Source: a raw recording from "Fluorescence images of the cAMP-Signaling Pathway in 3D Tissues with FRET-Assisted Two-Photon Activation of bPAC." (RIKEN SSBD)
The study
The authors fuse the light-activated adenylyl cyclase bPAC to mTFP1, meant to absorb two-photon light and pass the energy to bPAC by FRET (2pabPAC), so that cAMP production can be aimed at chosen cells. They read PKA activity with the FRET sensor Booster-PKA in MDCK cysts and mouse liver.

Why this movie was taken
It is one of several cyst recordings, compared with controls lacking 2pabPAC or carrying its Y72L mutant. A live 3D MDCK cyst expresses the sensor and 2pabPAC. Left: sensor brightness (grey). Right: smoothed acceptor/donor ratio over the baseline median, shaded by brightness, blue 0.80 through cyan, green and yellow to red 1.35 or more; higher means more PKA activity. Channel identity is inferred. Two-photon imaging at 1040 nm; mean of 5 central planes 2 µm apart; 0.166 µm/pixel after enlargement. Frames every 20 s: 5 baseline (0-80 s), 20 after local two-photon stimulation of one cell (159-539 s), 10 after whole-field one-photon light (585-765 s). Frames 6 and 27 are black and mark the pauses, when light is inferred to have been given; target position, dose and exact times are unknown. Contrast is fixed; motion and bleaching are uncorrected, so the ratio may drift slowly.

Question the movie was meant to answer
Does the PKA sensor ratio change after each light stimulus, and if so where in the cyst and when?

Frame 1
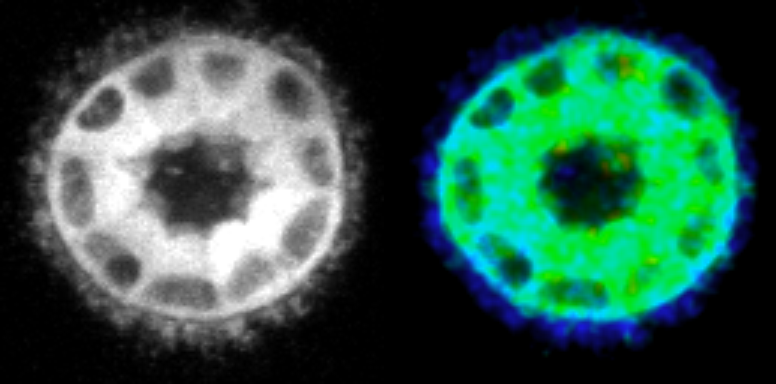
The MDCK cyst is a hollow ball of kidney epithelial cells, one layer thick, with apical faces enclosing a central lumen and basal faces turned outward. Here about ten cells form a closed ring, their nuclei lying toward the basal side as darker ovals because Booster-PKA is mostly cytosolic. Some cells are brighter, probably because they hold more sensor or are thicker there, but their ratio does not stand out.

In cells like these, hormone receptors normally drive adenylyl cyclase. cAMP frees PKA's catalytic subunits, while phosphodiesterases and phosphatases reverse the signal. In other work, cAMP makes MDCK cysts secrete fluid into the lumen. Here 2pabPAC supplies a light-driven cyclase, and PKA phosphorylation of the sensor should raise the ratio. Stimulating one cell asks whether cAMP signalling stays there or reaches neighbours, perhaps through gap junctions; whole-field light then tests whether the other cells can respond.

For now the cyst is at rest: the cytoplasmic ratio sits near baseline around the ring, and no cell stands apart. This relative scale cannot show that PKA is wholly inactive. High specks in the lumen and nuclei are probably noise from scarce sensor, and the slightly lower basal rim and dim fringe may be optical, so neither is good evidence of local PKA activity.

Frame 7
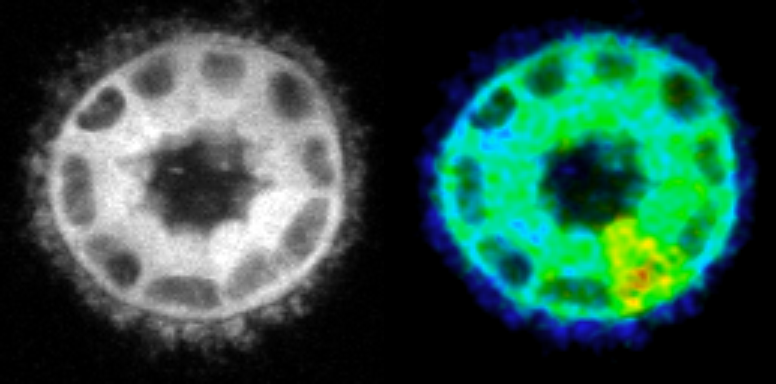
One cell in the ring has switched on PKA signalling. Through the baseline, all the cells stayed near rest, with only a faint downward ratio drift that may be bleaching. In the first frame after the pause, a single cell's ratio is clearly raised from its apical face to its basal side, while most of the ring stays near baseline. This fits two-photon activation of 2pabPAC: cAMP builds up, PKA's catalytic subunits are released and they phosphorylate Booster-PKA, all within the pause.

The signal fills the cell but drops steeply near its borders, so cAMP probably diffuses readily inside it, with little immediate escape. One adjacent cell looks slightly higher than the rest, too weakly to establish gap-junction spread. The highest values lie around the nucleus, where scarce sensor and plane averaging make nuclear PKA uncertain. The cell also dims slightly, so some light-induced bleaching could contribute; reversal over time would argue against that.

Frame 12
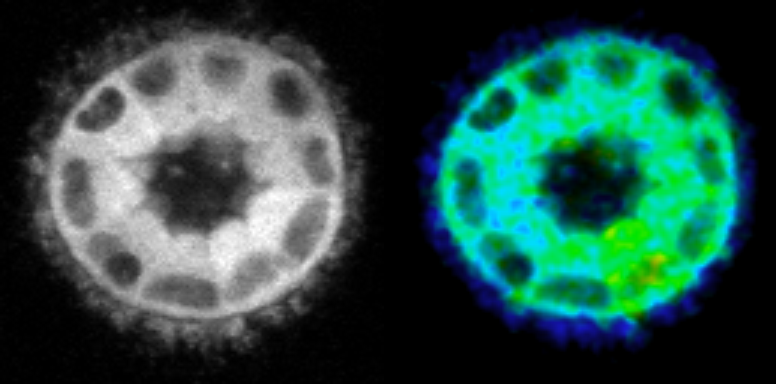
The stimulated cell is now switching its PKA signal off. Its ratio stays near its peak for about 20 s after the last note, then falls gradually over the next 80 s or so, fading from apical to basal side together. It remains above most of the ring, so recovery is only partial. In other work, bPAC returns to its dark state within tens of seconds, so cAMP production has probably stopped. Phosphodiesterases would then clear cAMP, PKA would reassemble, and phosphatases would strip phosphate from Booster-PKA; the sensor cannot show which step sets the pace.

This reversal argues against permanent bleaching as the main cause of the rise. The rest of the ring drifts slightly lower, but by less than the stimulated cell falls.

No clear wave reaches the neighbours as the signal fades. One adjacent cell stays marginally raised, so a small cAMP leak remains possible, but the strong response is still confined to one cell.

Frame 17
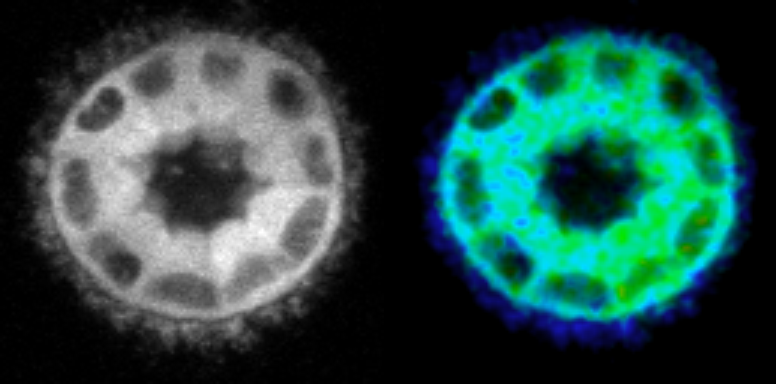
The stimulated cell has almost finished switching off its PKA signal. Its ratio is still clearly raised at 255 s, then declines over about a minute until, by 320-340 s, it is only slightly above the adjacent cells, with no sharp border left. Apical and basal cytoplasm fall together, as expected if cAMP is cleared and the sensor dephosphorylated throughout the cell. The pulse has thus lasted roughly three minutes, probably outlasting bPAC's own activity because phosphodiesterases and phosphatases need time to act.

The neighbours show no delayed rise as this cell recovers, which weakens the case for substantial gap-junction spread, though a leak cleared before it engages PKA would go unseen. The cells on the stimulated side remain a few percent higher than those opposite, but nearly the same gap was there before any light, so it is a standing difference between cells and not evidence of leaked cAMP.

The lumen and cell shapes hold steady, so this brief, one-cell pulse causes no visible swelling; in other work, MDCK cysts kept in forskolin enlarge over days (PMC3594167).

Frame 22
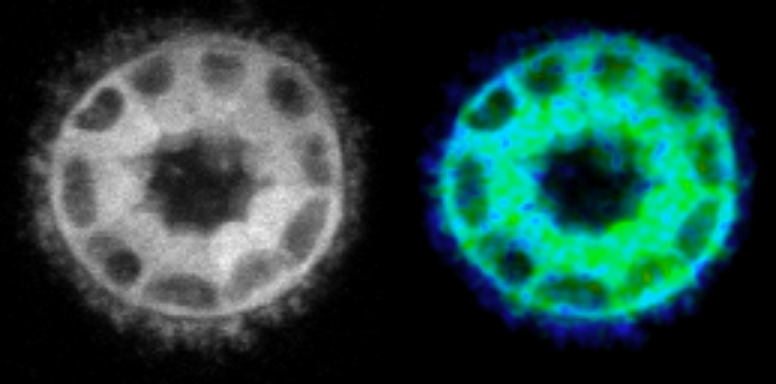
The cyst has settled back into a resting state, with PKA activity and its reversal apparently balanced in every cell. From 361 to 446 s no cell shows a sustained rise or fall in ratio, and the scattered high and low spots change from frame to frame as noise would. The stimulated cell shows no second pulse, which fits 2pabPAC having returned to its dark state, and the 1040 nm imaging light evidently does not reactivate it enough to register.

The neighbours also stay flat about two minutes after most of the pulse had faded, so any cAMP that leaked into them was probably too little, or cleared too fast, to engage PKA detectably. The stimulated side of the ring remains marginally higher than the side opposite, by about as much as before any light, so a standing difference between cells explains it better than a tail of PKA signalling. The stimulated cell itself still reads about 0.02 above its own starting position relative to the unstimulated cells, close to the noise, so slow sensor dephosphorylation there could contribute. The lumen keeps its size, so there is still no visible secretory response.

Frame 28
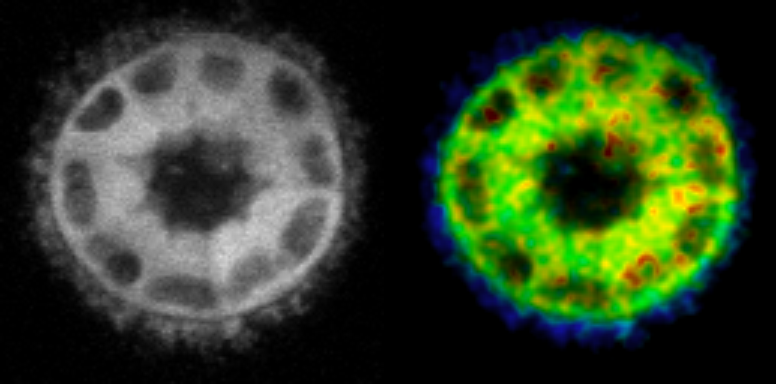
The whole cyst has now switched on PKA signalling. Every cell stays near rest through 531 s, but in the first frame after the second pause the ratio has jumped around the entire ring, from apical cytoplasm to basal side, by roughly 0.15-0.20 in each cell. This fits whole-field light activating 2pabPAC in all the cells at once, each making its own cAMP and freeing PKA to phosphorylate Booster-PKA. The onset fell within the roughly 40 s gap, so any order between cells is unseen.

The previously quiet cells evidently can respond, so their silence after the first stimulus was not for lack of working cyclase, PKA or sensor. That strengthens the view that too little cAMP reached them to engage PKA. The first target reaches about the same ratio as in its own pulse. Its side of the ring is again somewhat higher, but it rises no more than the opposite side, so this simply carries over the earlier offset.

The sensor dims slightly, so a light-induced artefact could contribute; reversal would argue against one. The lumen has not changed size.

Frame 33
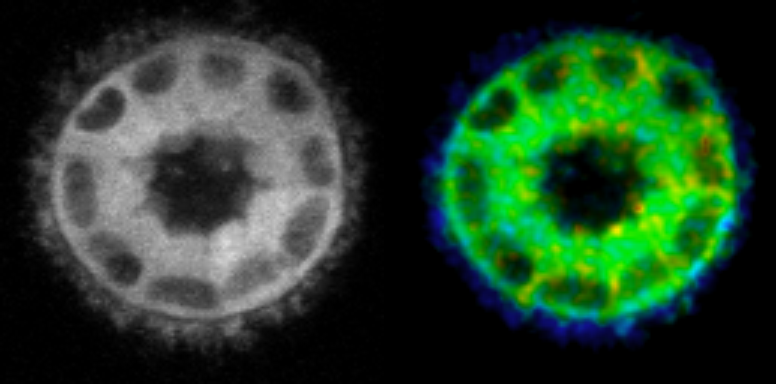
The whole cyst is now switching off its PKA signal, but is only about halfway there. The ratio holds near its peak around the ring until 595 s, falls most steeply from 616 to 638 s, then slows, so that by 680 s rather more than half of the rise still remains in most cells. Apical and basal cytoplasm fall together, with no wave from cell to cell. As 2pabPAC goes dark, phosphodiesterases probably clear cAMP in every cell in parallel while phosphatases reset Booster-PKA. This reversal argues against a lasting bleaching artefact.

With all the cells activated alike, neighbours offer little sink for cAMP. In the first target, just under half of this pulse is left about 100 s after the first frame that showed it, much as at the same delay in its own pulse; the ring as a whole keeps slightly more, about 55%. Loss to neighbours therefore seems to add little to clearance within the cell, though the unknown light doses limit this comparison. The first target no longer stands above the ring; the highest ratios are now in other cells, including one across the lumen. The lumen still shows no swelling.

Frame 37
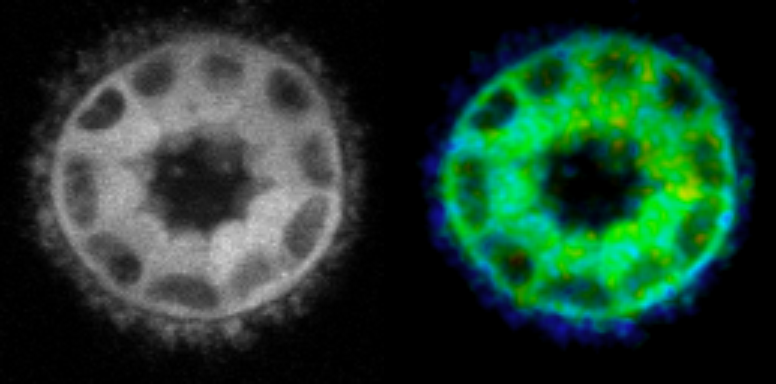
The cyst is still switching off its second PKA pulse and has not yet returned to rest. The ratio eases down around the whole ring up to the last frame, and at 765 s about a third of the rise remains: every cell sits above its level just before the whole-field light, and there is no undershoot. The fast phase of recovery is over, so this slow tail probably reflects the last cAMP being degraded and the remaining Booster-PKA dephosphorylated.

Recovery is uneven. The first target is furthest along, with about a quarter of its rise left, whereas a cell across the lumen keeps nearly half. Differences in phosphodiesterase or phosphatase activity, or in 2pabPAC, could explain this, but the gaps are only a few times the noise.

Taken together, one-cell activation gave a reversible PKA pulse largely confined to that cell, and whole-field activation gave a largely reversible one in every cell. Without the 2pabPAC-free and Y72L controls, this movie alone cannot prove that the cyclase caused them. The lumen keeps its size, so no secretory swelling appears within these three minutes.

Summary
The MDCK cyst is a single layer of kidney epithelial cells around a lumen. Light-activated 2pabPAC should make cAMP, which frees PKA to phosphorylate Booster-PKA; phosphodiesterases and phosphatases reverse this. Times here are label times, which run up to about 30 s behind the stated acquisition times. The cells rested through baseline, with small standing ratio differences between the two sides of the ring. After the first pause, one cell switched on PKA signalling by 128 s, from apical to basal side, raising its ratio by about 0.15. Its pulse had about halved by 234 s and was almost gone by 320-340 s, while its neighbours showed no comparable rise. The cyst was quiet at 446 s.

After the second pause, every cell responded by 574 s, by roughly 0.15-0.20, so the silent neighbours had been competent all along. The signal fell most steeply around 616-638 s, but more than half of the rise remained at 680 s and about a third at 765 s. Recovery was uneven: every cell was still above its level before the second light, the first target least of all. Sensor brightness declined overall, mainly from bleaching, and the lumen did not visibly swell.

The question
Yes: the ratio changes after each stimulus. After the first, it rises in essentially one cell, already in the first frame after the pause (labelled 128 s, acquired at 159 s), and is reversing at 234 s; 446 s shows the cyst near rest. After the second, it rises around the whole ring in the first frame (labelled 574 s, acquired at 585 s) and has partly and unevenly reversed by 765 s. The movie answers where clearly at cell scale, but when only partly, because both onsets fall within the pauses. A weak leak into an adjacent cell, about 0.02 and close to the noise, cannot be excluded. In two control cysts lacking 2pabPAC from the same dataset the ratio only drifts down, by about 10%, with no rise after either stimulus, so light or bleaching alone does not make these pulses. In another 2pabPAC cyst, three separate cells respond in the same confined way. This supports attribution to 2pabPAC; the Y72L control was not examined here, and the inferred channels and target position also limit the interpretation.

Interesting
1. Cells recover unevenly after whole-field activation (765 s). A cell across the lumen from the first target keeps nearly half of its rise, the target about a quarter. The slower cells may have weaker phosphodiesterase or phosphatase activity, or more 2pabPAC. Moderate confidence in the difference, low in the cause, since drift or bleaching could contribute. Test: record longer, measure 2pabPAC per cell, and inhibit phosphodiesterases.

2. Cells differing in sensor brightness rise by similar amounts at 574 s, and the first target reaches about the same ratio (near 1.15) under both kinds of light. PKA or the sensor may be near saturation, which would hide differences in cAMP. Low to moderate confidence; ratios should partly cancel sensor amount anyway. Test: graded light doses, then forskolin with a phosphodiesterase inhibitor to find the maximum, alongside a direct cAMP sensor.

3. In the first target, both pulses fade at nearly the same rate, with just under half left after 100 s, although its neighbours could drain cAMP only in the first. Clearance inside each cell may outpace gap-junction loss. Low confidence, because doses are unknown, the ring as a whole fades slightly more slowly, and in the three-cell cyst the whole-field pulse lasts much longer than the local ones. A larger cAMP load or a lost sink could each explain that. Test: match doses, then block gap junctions or phosphodiesterases and look for neighbour responses with a cAMP sensor.

